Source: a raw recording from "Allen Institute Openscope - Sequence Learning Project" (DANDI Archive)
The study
Head-fixed mice on a running wheel passively watch three 2 s greyscale natural movie clips (A, B, C) while two-photon microscopy images four visual cortical areas at two depths each. Random-order sessions come before and after training with the fixed sequence A-B-C.

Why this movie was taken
One of many recordings made to compare activity before, during and after training; not chosen for its content. Awake male mouse 683238 (103 days, Cux2-CreERT2;Camk2a-tTA;Ai93), three earlier training sessions on record, 24 min into a random-order session. Area PM, 277 µm deep. GCaMP6f in upper-layer excitatory neurons brightens when a cell fires. Left: fluorescence. Right: same field, dF/F against each pixel's median in this clip, 0% black to 36% white; flickering speckle is noise. 142 frames over 59.32 s, each averaging 4 raw frames; motion-corrected, cropped, shrunk, smoothed; 1.18 µm pixels. One plane; may be rotated or mirrored. Running speed 0 throughout. Stimuli change every 2 s; from 0.8 s (g = grey screen; C already on at 0 s): B g g B g C B C g C C A C g C C C B A A g A A C A B B C C A.

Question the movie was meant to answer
Which cells, if any, change brightness, when, and does this relate to the clip or grey screen shown?

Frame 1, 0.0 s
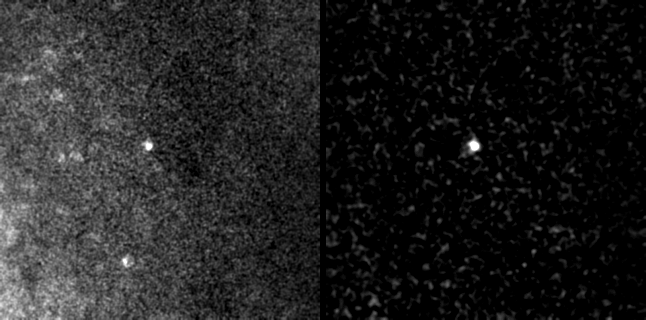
The system is a patch of higher visual area PM, sampled at 277 µm in the upper layers, where Cux2-driven excitatory neurons carry GCaMP6f. When such a neuron fires, calcium enters through voltage-gated channels and binds the sensor, so the soma brightens within tens to hundreds of milliseconds and then fades over several hundred milliseconds. The signal is therefore a smoothed trace of recent spiking. In other recordings, upper-layer cortical neurons fire sparsely, often to particular features of natural movies and unreliably across repeats. Here clips A, B, C and grey come in random order to a stationary mouse that has already seen A-B-C in training, so repeats can test whether any cell follows a clip.

At the start, with C on screen, the population is mostly quiet, but one neuron is strongly active: its compact soma stands well above its own median, with a weaker skirt that may be proximal dendrites or surrounding neuropil. A second soma, bright in fluorescence, is nearly absent from dF/F, so it is near its usual level; high resting calcium or heavy sensor expression could explain that. Diffuse neuropil is brighter along one side without a matching dF/F rise. One event during C cannot establish a preference for C.

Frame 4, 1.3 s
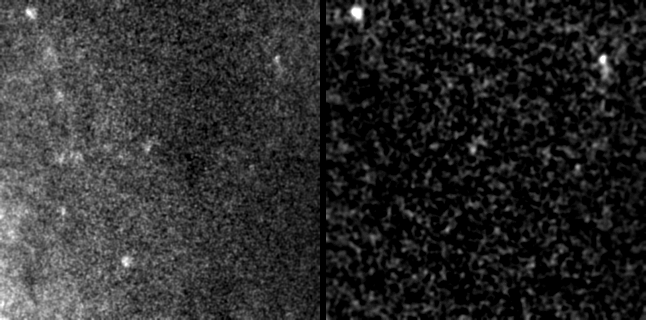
Activity passes from one sparse set of neurons to another as clip C gives way to B. The neuron that was firing at the start dims sharply within 0.4 s and keeps only a weak residue to 1.3 s. This fits a burst that had ended or nearly ended, leaving calcium to be pumped out and to unbind from GCaMP6f, perhaps with a few late spikes.

About half a second after B begins, two widely separated neurons brighten together from near baseline. One is a compact soma; the other has a bright spot with a fainter tail, perhaps a soma with a proximal dendrite. Their onset within one frame suggests shared visual drive, but a single B onset cannot separate this from coincidence.

The dF/F background also rises across the field, adding nearly the same absolute signal to dim and to strongly labelled tissue. Neuropil activity should scale with labelling, so stray light from the screen is the likelier source. The persistently bright soma remains near its usual level.

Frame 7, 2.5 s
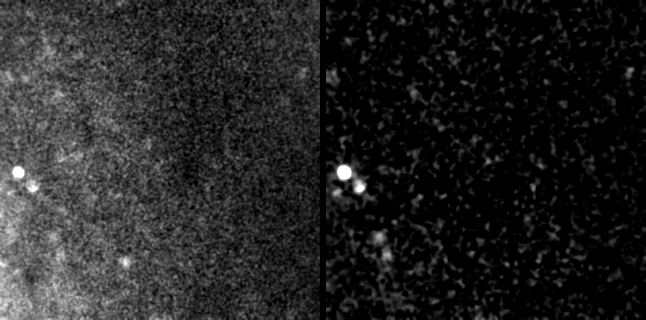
Clip B is driving, or at least coinciding with, a succession of brief responses in different neurons. The two cells that brightened early in B have both faded by 2.1 s, the tailed one first, so neither fired strongly throughout the clip. As they fade, a soma near the field edge starts rising about 0.9 s into B, becomes the brightest cell within the next 0.4 s and stays so at 2.5 s. That steep rise and plateau suggest a burst of spikes rather than one or two.

Its close neighbour is only faint at 2.1 s but clearly active at 2.5 s. The lag argues against simple light spill from the bright cell; shared input or local excitation could explain it, but so could chance. Another soma brightened briefly at 1.7–2.1 s, and two diffuse patches rise weakly, perhaps out-of-focus cells. The field-wide dF/F haze has receded.

Such staggering could reflect different moments of B's content, which later B presentations can test.

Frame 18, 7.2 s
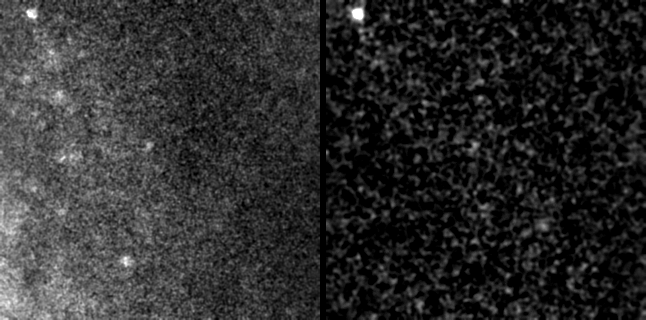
Activity thins out as B gives way to 4 s of grey, but it does not stop. The strongest B cell fades through 3.4 s to a faint trace at 4.2 s, and its neighbour is already near baseline by 3.4 s. This fits calcium clearance after bursts, although display saturation hides whether the stronger cell kept spiking.

Another soma at the field edge, faint at 2.5 s, saturates the dF/F display at 2.9 s, only 0.1 s into grey. That leaves too little time for an offset response, so late-B drive or spontaneous firing is likelier; it is about half faded by 4.2 s. One of the two diffuse patches of late B also sharpens into a bright compact soma at 2.9 s, then fades. Different somata follow at 3.8 s, 1.0 s into grey, and from 4.6 to 5.5 s. The second began before the next grey period, which brought no image change, so its firing is probably spontaneous.

When B returns, the same compact soma that led the first B is bright at 7.2 s, about 0.4 s in, with a field-wide haze as before. The other late-B cells are silent, but their phase of the clip has not yet come.

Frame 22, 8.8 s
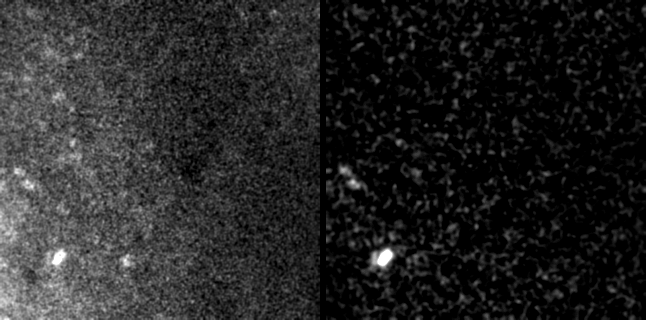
Clip B again engages neurons from its first showing, in a similar order. The early-B soma, the one that led the first B, stays bright to 7.6 s, dims by 8.0 s and is near baseline at 8.8 s, as expected when firing ends and calcium clears. The neighbouring pair that fired late in the first B turns on at about 8.0 s, 1.2 s into the clip, but only weakly, which probably reflects a few spikes in each.

The strongest event comes last. A soma that was a faint patch late in the first B, and is faint again at 8.4 s, exceeds the display range at 8.8 s, a jump that suggests a burst. Because its rise began before grey replaced B, late-B content is the likelier trigger, though spontaneous firing remains possible.

Matching positions show that the same cells recur near the same moments of B, with very different strength each time, so clip drive becomes more plausible than chance. The tailed cell of the first B does not return. The field-wide haze also repeats its course, as added screen light would.

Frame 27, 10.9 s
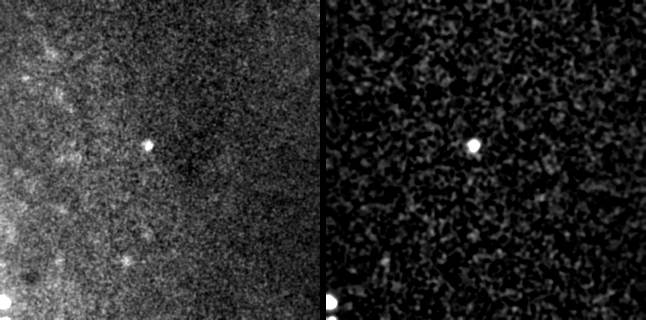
The cortex keeps producing sparse bursts with no movie on screen. The strong late-B neuron dims steadily through 9.3 and 9.7 s to a faint trace at 10.1 s, a roughly one-second decline that fits calcium clearance after a burst, perhaps stretched by a few later spikes. The weaker pair is silent by 9.3 s.

Two other somata brighten at 9.7 s, about 0.9 s into grey, one strongly and one modestly, and fade soon after. A neuron at the field corner, with another cut off by the edge, then rises from 10.1 s to saturate the display by 10.5 s. A compact soma nearer the centre jumps from baseline between those frames and stays bright at 10.9 s. Its position matches the neuron that was firing in C at 0 s, so this cell can burst in C and in grey.

C began only at 10.8 s, so it cannot have started these strong events. They come too late for a simple B-offset response and are probably spontaneous, though a delayed effect of B is possible.

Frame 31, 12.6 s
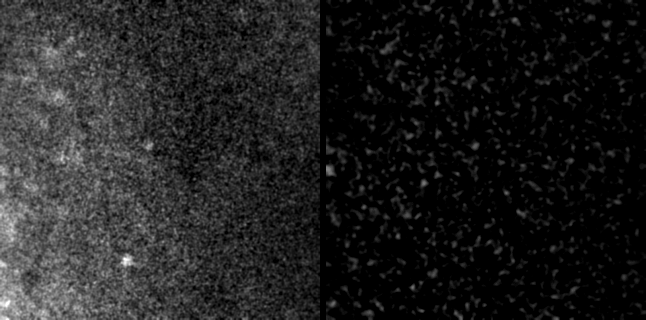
Clip C recruits little new strong firing here; the network mostly settles after the bursts that began in grey. The central neuron drops sharply by 11.4 s, lingers at a similar modest level through 11.8 and 12.2 s, then nears baseline by 12.6 s. That pause is longer than smooth calcium clearance would predict, so a few extra spikes probably topped it up. The corner neuron still saturates the display at 11.4 s, 0.6 s into C, then fades, so C may have prolonged its firing without having started it.

One small soma near the edge brightens at 11.4 s. It was also the modest one at 9.7 s in grey, so a C response is not needed to explain it. A spot at the field edge at 12.6 s is too weak to interpret.

The haze recedes across the field by 12.2–12.6 s. Because it adds nearly equally to dim and bright tissue, it more likely follows the screen than a quieting of neuropil. The central neuron fired about 1.2 s into C at the start; at that phase now it holds only a residue, and no new cell fires comparably.

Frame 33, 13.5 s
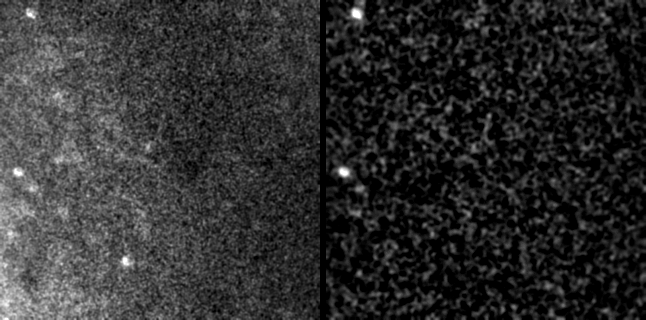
Clip B's return is accompanied by an abrupt burst in two widely separated neurons. B began at 12.8 s, and both are still near baseline at 13.0 s. By 13.5 s, 0.7 s into the clip, each saturates the dF/F display as a compact soma, which fits several closely spaced spikes. The one near the field corner has a faint extension, possibly a proximal dendrite. The other has a weakly raised neighbour, a second cell firing little.

The corner soma is the same neuron that fired early in both previous Bs, so it has now responded 0.4–0.8 s into three Bs in a row, after C, grey and C. That makes a clip-locked response likely and shows it does not depend on one preceding stimulus. Its partner is not the tailed cell of the first B. It is the strong late-B neuron, beside its usual neighbour, now starting a few hundred milliseconds earlier in the clip.

The haze rises again across the field, with nearly equal strength in dim and bright tissue, as screen light would give. The edge spot at 12.6 s vanished by 13.0 s, and the persistently bright soma stays near its median.

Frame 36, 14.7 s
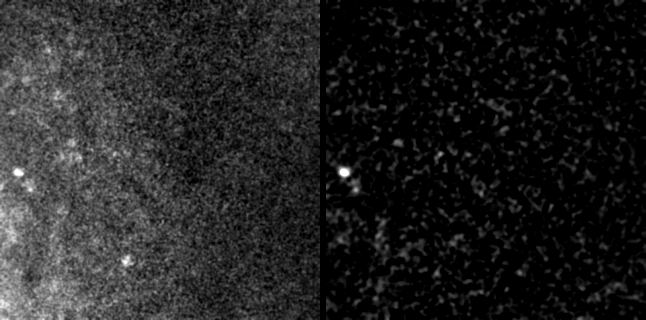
Clip B now sustains one neuron while its early partner falls silent. The soma near the field edge, the strong late-B cell of the first showing, saturates the dF/F display from 13.5 to 14.7 s, 0.7 to 1.9 s into B, so it probably kept spiking, although saturation hides any decay. The corner neuron has returned almost to baseline by 13.9 s, a drop that fits a brief burst and fast calcium clearance.

The sustained cell's close neighbour, weak at 13.5 s and indistinct at 13.9 s, is clearly active at 14.3 s and fades by 14.7 s. This pair has now fired in the second half of all three Bs, weakly in the second, with the neighbour lagging or weaker. Another edge soma flashes only at 14.3 s, probably from a brief burst; the tissue did not shift measurably then.

The early cell followed by the later pair is therefore the same cells in the same order, which strengthens the case for clip-timed activity. The strong cell's onset still moved from about 0.9 s to 0.7 s or less after B began, so its timing is loose.

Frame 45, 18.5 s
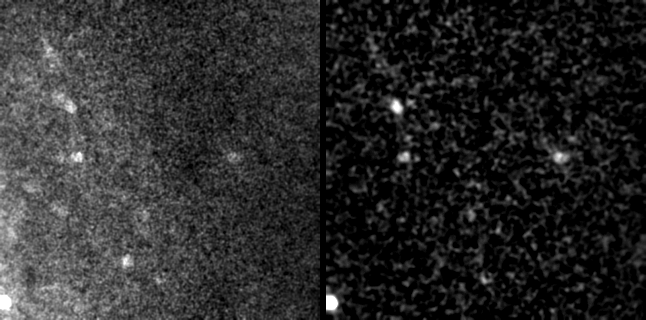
Firing passes from the B-active neuron to different cells late in C, and then a separate group fires during grey. The sustained B cell drops sharply by 15.1 s, 0.3 s into C, and leaves a weak, diffuse trace at 16.0 s. That suggests spiking largely stopped near the B-C switch, leaving calcium to clear.

By 16.8 s, as C ends, a compact soma and the corner neuron of 10.5 s both saturate the display. The compact one, which also fired as grey replaced B at 2.9 s, is near baseline by 17.2 s, which fits a brief burst. The corner cell, already bright at 16.4 s, fades by 17.7 s and strongly brightens again by 18.1 s, so it must have fired anew. It has now burst in grey twice and late in C once. Three other somata are also active by 18.5 s, 1.7 s into grey and before the next C, too late for a simple offset response. Shared spontaneous drive is plausible.

At 16.0 s, 1.2 s into C, no soma fires comparably to the strong cell at 0 s, which again weakens the case that C drove it.

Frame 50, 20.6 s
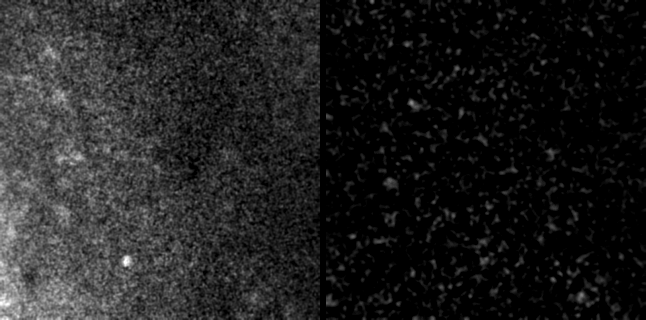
Clip C again follows grey, and the network quiets rather than joining in a strong common response. C began at 18.8 s. Of the cells already active in grey, one has largely faded by 18.9 s, and the compact upper one stays bright then but is near baseline by 19.4 s. The corner neuron saturates through 18.9 s, then declines to nothing clear by 20.6 s, as expected when bursts end and calcium clears. Another soma dims by 19.4 s and brightens modestly again at 19.8–20.2 s, 1.0–1.4 s into C, so it probably fired a few more spikes.

Only brief or weak events start within C: a small soma at 19.8 s, one beside the silenced upper cell at 20.2 s, fading by 20.6 s, and a faint one that appears at 20.2 s and persists. They could be C-timed or spontaneous.

The haze recedes late in C, as it did at 12.2–12.6 s, so it repeats with the clip; its nearly even strength across dim and bright tissue points to the screen. The compact partner of the corner cell at 16.8 s has not fired again 1.8 s into this C, which weakens a late-C explanation, although that earlier frame fell slightly later in the clip.

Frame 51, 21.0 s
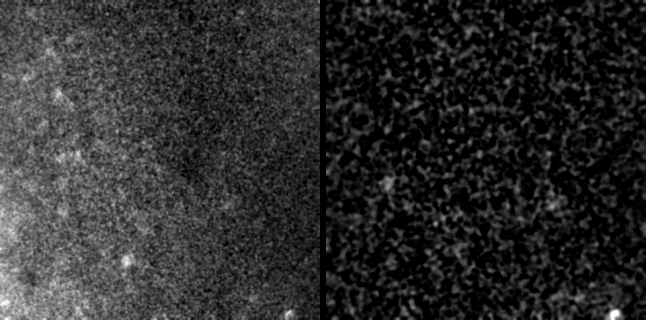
One neuron at the field edge fires abruptly around the moment clip C ends and starts again. Its soma goes from barely above its median at 20.6 s to saturating the dF/F display at 21.0 s, and it is also plainly visible in raw fluorescence, so a burst is likelier than a single spike. The repeat of C began at 20.8 s, leaving only about 0.2 s for visual drive and sensor rise, so the burst could answer the restart, late content of the first C, or neither. The same soma was weakly raised at 0.8 s, when the first C ended, which hints at late-C content. It is not the corner cell that saturated as C ended at 16.8 s.

The weakly active soma on the opposite side persists, while other faint somata fade.

The haze rises across the whole field by a nearly equal amount in dim and bright tissue, while the tissue stays in register. Stray screen light as C restarts is therefore likelier than a focus shift or neuropil drive.

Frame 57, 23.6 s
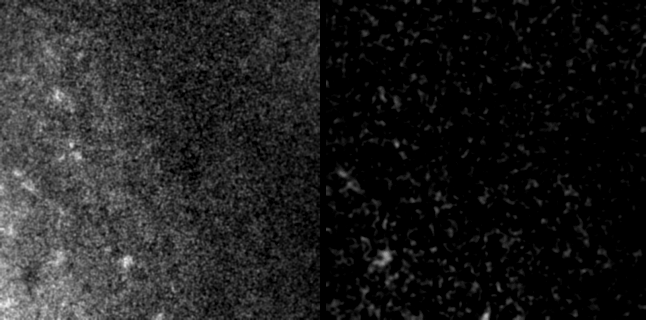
A strong, brief burst occurs midway through the repeated C. The edge neuron from the C-C switch is nearly dim by 21.5 s, so its firing was short. A soma then jumps to saturate the dF/F display at 21.9 s, 1.1 s into C, and holds through 22.3 s before falling to a weaker level at 22.7 s. Spiking probably stopped around 22.3 s, leaving calcium to clear rapidly. Its small neighbour, faintly active since 20.2 s, strengthens only at 22.3 s and outlasts it at 22.7 s, so it is not simply spill from the brighter cell.

The bursting soma is not the central cell of 0 s. It is the one that fired in grey at 18.5 s and again 1.0–1.4 s into the previous C, so it has now fired at this phase of two successive Cs, though not only in C. A different edge cell rises at 22.3–22.7 s, late in C; it is not the corner cell of 16.8 s.

Clip A, first shown from 22.8 s, initially recruits little: by 23.6 s only diffuse patches and weak edge activity appear. The haze recedes further, so unlike B, this A's onset brings no clear field-wide rise.

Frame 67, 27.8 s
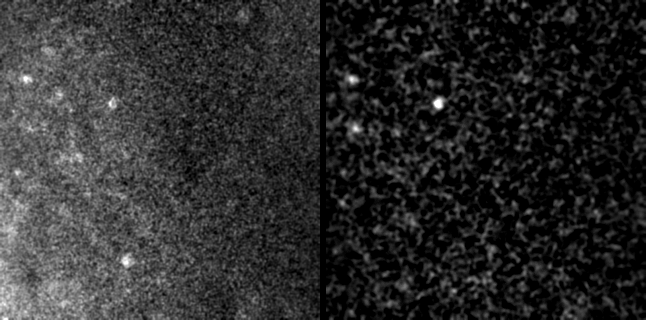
One neuron fires strongly in the second half of clip A, the network stays quiet through C, and a separate group then fires in grey. The A-active cell, near the persistently bright soma, is a diffuse patch at 23.6 s and saturates the dF/F display at 24.0 s, 1.2 s into A, with short extensions that may be proximal dendrites. It is still strong at 24.4 s and collapses to a small residue by 24.8 s, so spiking probably stopped soon after 24.4 s. It is the same neuron that burst as the second B ended at 8.8 s, so it is not selective for A.

No soma fires strongly at 25.7, 26.5 or 26.9 s, so none of the late-C activity seen earlier recurs, further weakening a reliable C response. By 27.8 s, 1.0 s into grey, one compact soma saturates and two others are clearly active, all from near baseline at 26.9 s. The compact one also fired 1.0 s into grey at 3.8 s, and one companion was active in grey at 9.7 s. Recurrence in grey suggests spontaneous ensembles or a delayed offset response.

The haze falls through A and returns in grey with nearly even strength across dim and bright tissue, favouring screen light over neuropil drive.

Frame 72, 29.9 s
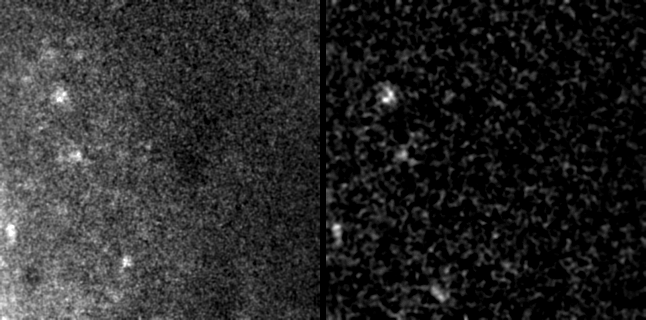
Firing in grey moves from one group to another and carries over into clip C. The compact neuron and its two companions fade between 28.2 and 28.6 s, although the upper edge cell first peaks at 28.2 s. An edge soma lower down then appears at 28.2 s and saturates the dF/F display by 28.6 s. C began only at 28.8 s, so it cannot have started this burst. Its adjoining neighbour strengthens at 29.0 s and remains at 29.9 s as the first cell dims, which suggests a second neuron rather than spill. A more central soma also rises before C and lingers weakly. It is the cell that burst midway through C at 21.9 s, and starting in grey here shows again that C is not required.

By 29.9 s, 1.1 s into C, a broad, patchy soma near the upper group rises from baseline. Its ring-like outline fits cytoplasmic GCaMP6f around a dark nucleus. Strong firing also fell at this phase at 0 and 21.9 s, but in two other neurons, and most Cs lacked it. The shared phase is therefore not evidence that one cell follows C.

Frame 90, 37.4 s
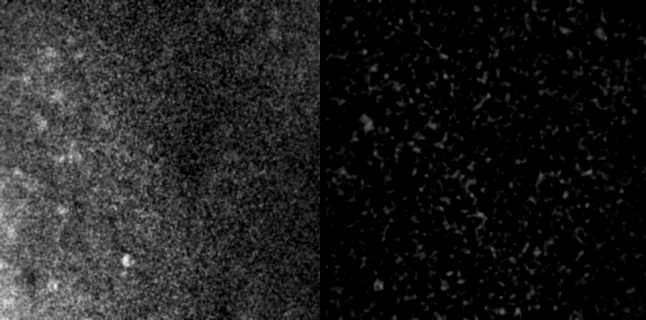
The neuron that fired in the first three Bs fires again in B, but also in C. This compact soma near the field edge bursts at 30.3 s, late in C, stays bright across the switch to 31.6 s, is near baseline by 32.4 s and is only weak at 33.7 s. It then saturates the dF/F display from 35.8 s, 1.0 s into B, through 36.2 s. It has now fired in all four Bs, weakly in the second, and not in A, so it prefers B without being exclusive to it. A neighbour is weakly active at 33.7 s and strong at 35.8 s, so the two may share input. The early-B corner neuron shows at most a trace at 35.3 s.

Two other edge cells repeat C-related bursts. One fires at 31.1 and again at 32.8–33.2 s, each time around a C-to-C switch, as at 21.0 s. The other saturates at 34.5 s, late in C, as it did less strongly at 22.7 s. Late-C content or the restart could drive them, but most other Cs lacked them.

The broad soma of 29.9 s does not recur in the next two Cs, which weakens a mid-C response. The haze is again low late in C and early in A.

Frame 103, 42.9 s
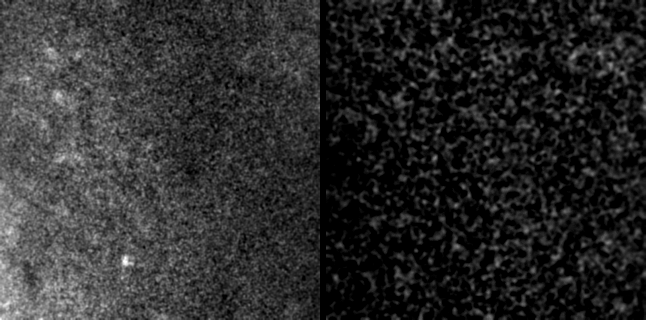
Clip A recruits two successive groups of neurons. Late in the first A, by 38.3 s, two cells go from near baseline to bright dF/F: a compact soma near the persistently bright one, and another with thin extensions that are probably dendrites filled by a burst's calcium. Neither is the A-active cell of 24.0–24.4 s, which lies about 12 µm from the compact soma and 40 µm from the extended one. A third, at the field edge, follows at 38.7 s.

These are weaker by 39.1 s, after A restarts. Three other, widely separated somata then burst together at 39.5 s, 0.7 s into the second A, two of them lasting to 40.0 s; these are the strongest events here. They were silent at this phase of the preceding A, so a fixed early-A response does not explain them. The compact neuron brightens slightly again at 40.4 s, 1.6 s into the repeat, so it probably fired a few more spikes.

Grey silences this group by 41.2 s. The upper edge cell that peaked 1.4 s into grey at 28.2 s fires again at 42.1 s, 1.3 s into grey, and is quiet by 42.9 s, which suggests a grey-linked or spontaneous tendency.

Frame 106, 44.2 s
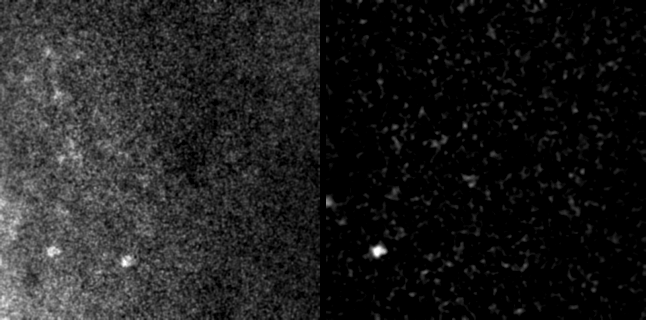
Clip A again recruits the compact neuron near the persistently bright soma, late in the clip. A began at 42.8 s. This soma is faint at 43.3 s, modestly brighter at 43.8 s and saturates the dF/F display at 44.2 s, 1.4 s into A. It is also plain in raw fluorescence, so a few spikes probably preceded a burst. By position it is the cell that burst 1.5 s into A at 38.3 s and brightened slightly at 40.4 s. It has now fired late in three successive As and not detectably in any B or C, which makes it a good candidate for A-timed firing. It was not the cell active in the first A, when a neighbour about 12 µm away fired instead.

The strong response after grey, against the weaker one in the A that followed A, fits adaptation with recovery, although chance variation could do the same.

Earlier, two other small somata flash at 43.3 s and largely fade by 43.8 s, probably brief spiking soon after A's onset. The haze recedes late in A, as in the first A, which fits screen light.

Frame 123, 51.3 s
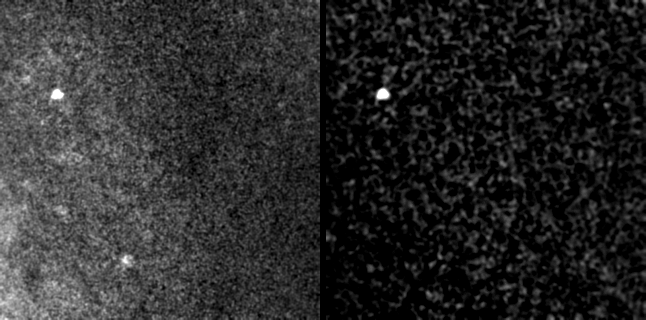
The late-A neuron answers one more A and then stops. After 44.2 s it stays bright to 44.6 s, dips, and brightens again at 45.4 and at 46.3 s, 1.5 s into the repeated A, but below its level in the preceding A. That makes four successive As, again weaker when A follows A, as adaptation would predict. It is silent through C and the whole A from 48.8 s, so the response is unreliable. An edge soma bursts beside it at 46.3 s.

A second neuron begins a separate series. This compact soma saturates the dF/F display at 45.0–45.4 s, early in A, is weakly active at 49.6 s in the next A, and saturates in the same place at 51.3 s, 0.5 s into B. Calcium returned to near baseline in between, so it fired anew, and firing in both clips argues against strict selectivity.

The early-B corner neuron and the strong B cell with its neighbour all remain silent so far in this B. Two of these three had been active by this phase of the previous B only weakly, so a longer look is needed. The haze surges with B, as at every earlier B onset, which fits screen light.

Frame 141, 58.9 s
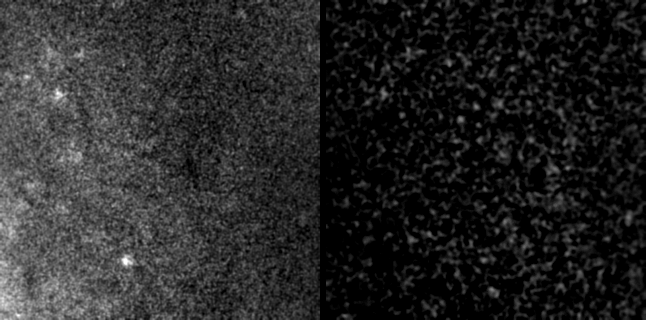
A single neuron bursts in B, again in the repeated B and again in C, so its firing does not select one clip. The compact soma that saturated the dF/F display 0.5 s into B leaves a weak residue at 52.6 s, then brightens again at 53.4 s, 0.6 s into the repeated B, less strongly. It is near baseline at 53.9 and 55.1 s, rises by 56.0 s and saturates in the same place at 56.4 s, 1.6 s into C. With its earlier burst in A, it has fired in all three clips, always after a quiet first 44 s, which favours a change in its internal drive over clip tuning.

The neurons that followed B earlier stay silent: the early corner cell, the strong late cell and its neighbour show nothing through either B. Their B responses are therefore unreliable across a minute, perhaps through adaptation or a change in state or gaze, which were not measured here.

A few separate somata are weakly active at 53.9 s and gone by 55.1 s, probably after few spikes. The repeated C is quiet at 57.6 s. The haze is again low late in B and C. At 58.9 s A is only 0.1 s old, too early to judge its response.

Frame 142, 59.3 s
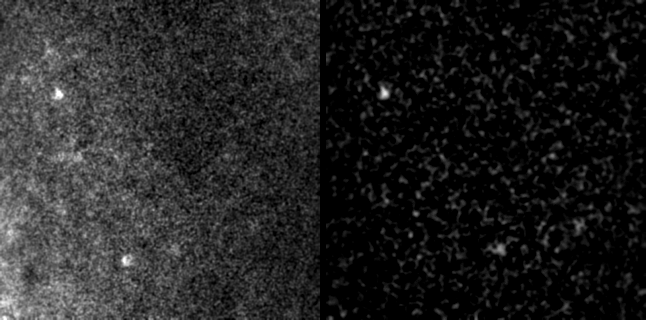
The neuron that burst in A, B and C over the last fifteen seconds fires once more, about half a second into clip A, while the rest of the population stays mostly quiet. Its compact soma is barely above its median at 58.9 s and becomes by far the strongest dF/F signal by 59.3 s. It also brightens in raw fluorescence, so several closely spaced spikes are likely. A starts at 58.8 s, so visual drive is plausible. This cell was also active early in the As at 44.8 and, weakly, 48.8 s, but not in the first four As, and it has fired early in both late Bs and later in C. A recent rise in its excitability explains this better than a preference for A.

A second soma, near the persistently bright one, rises weakly and is just discernible in fluorescence, perhaps from a few spikes. The persistently bright soma stays near its median. The haze had risen briefly at A's onset and is thinning by 59.3 s, the fast course expected of screen light. The clip ends before late-A firing can be tested.

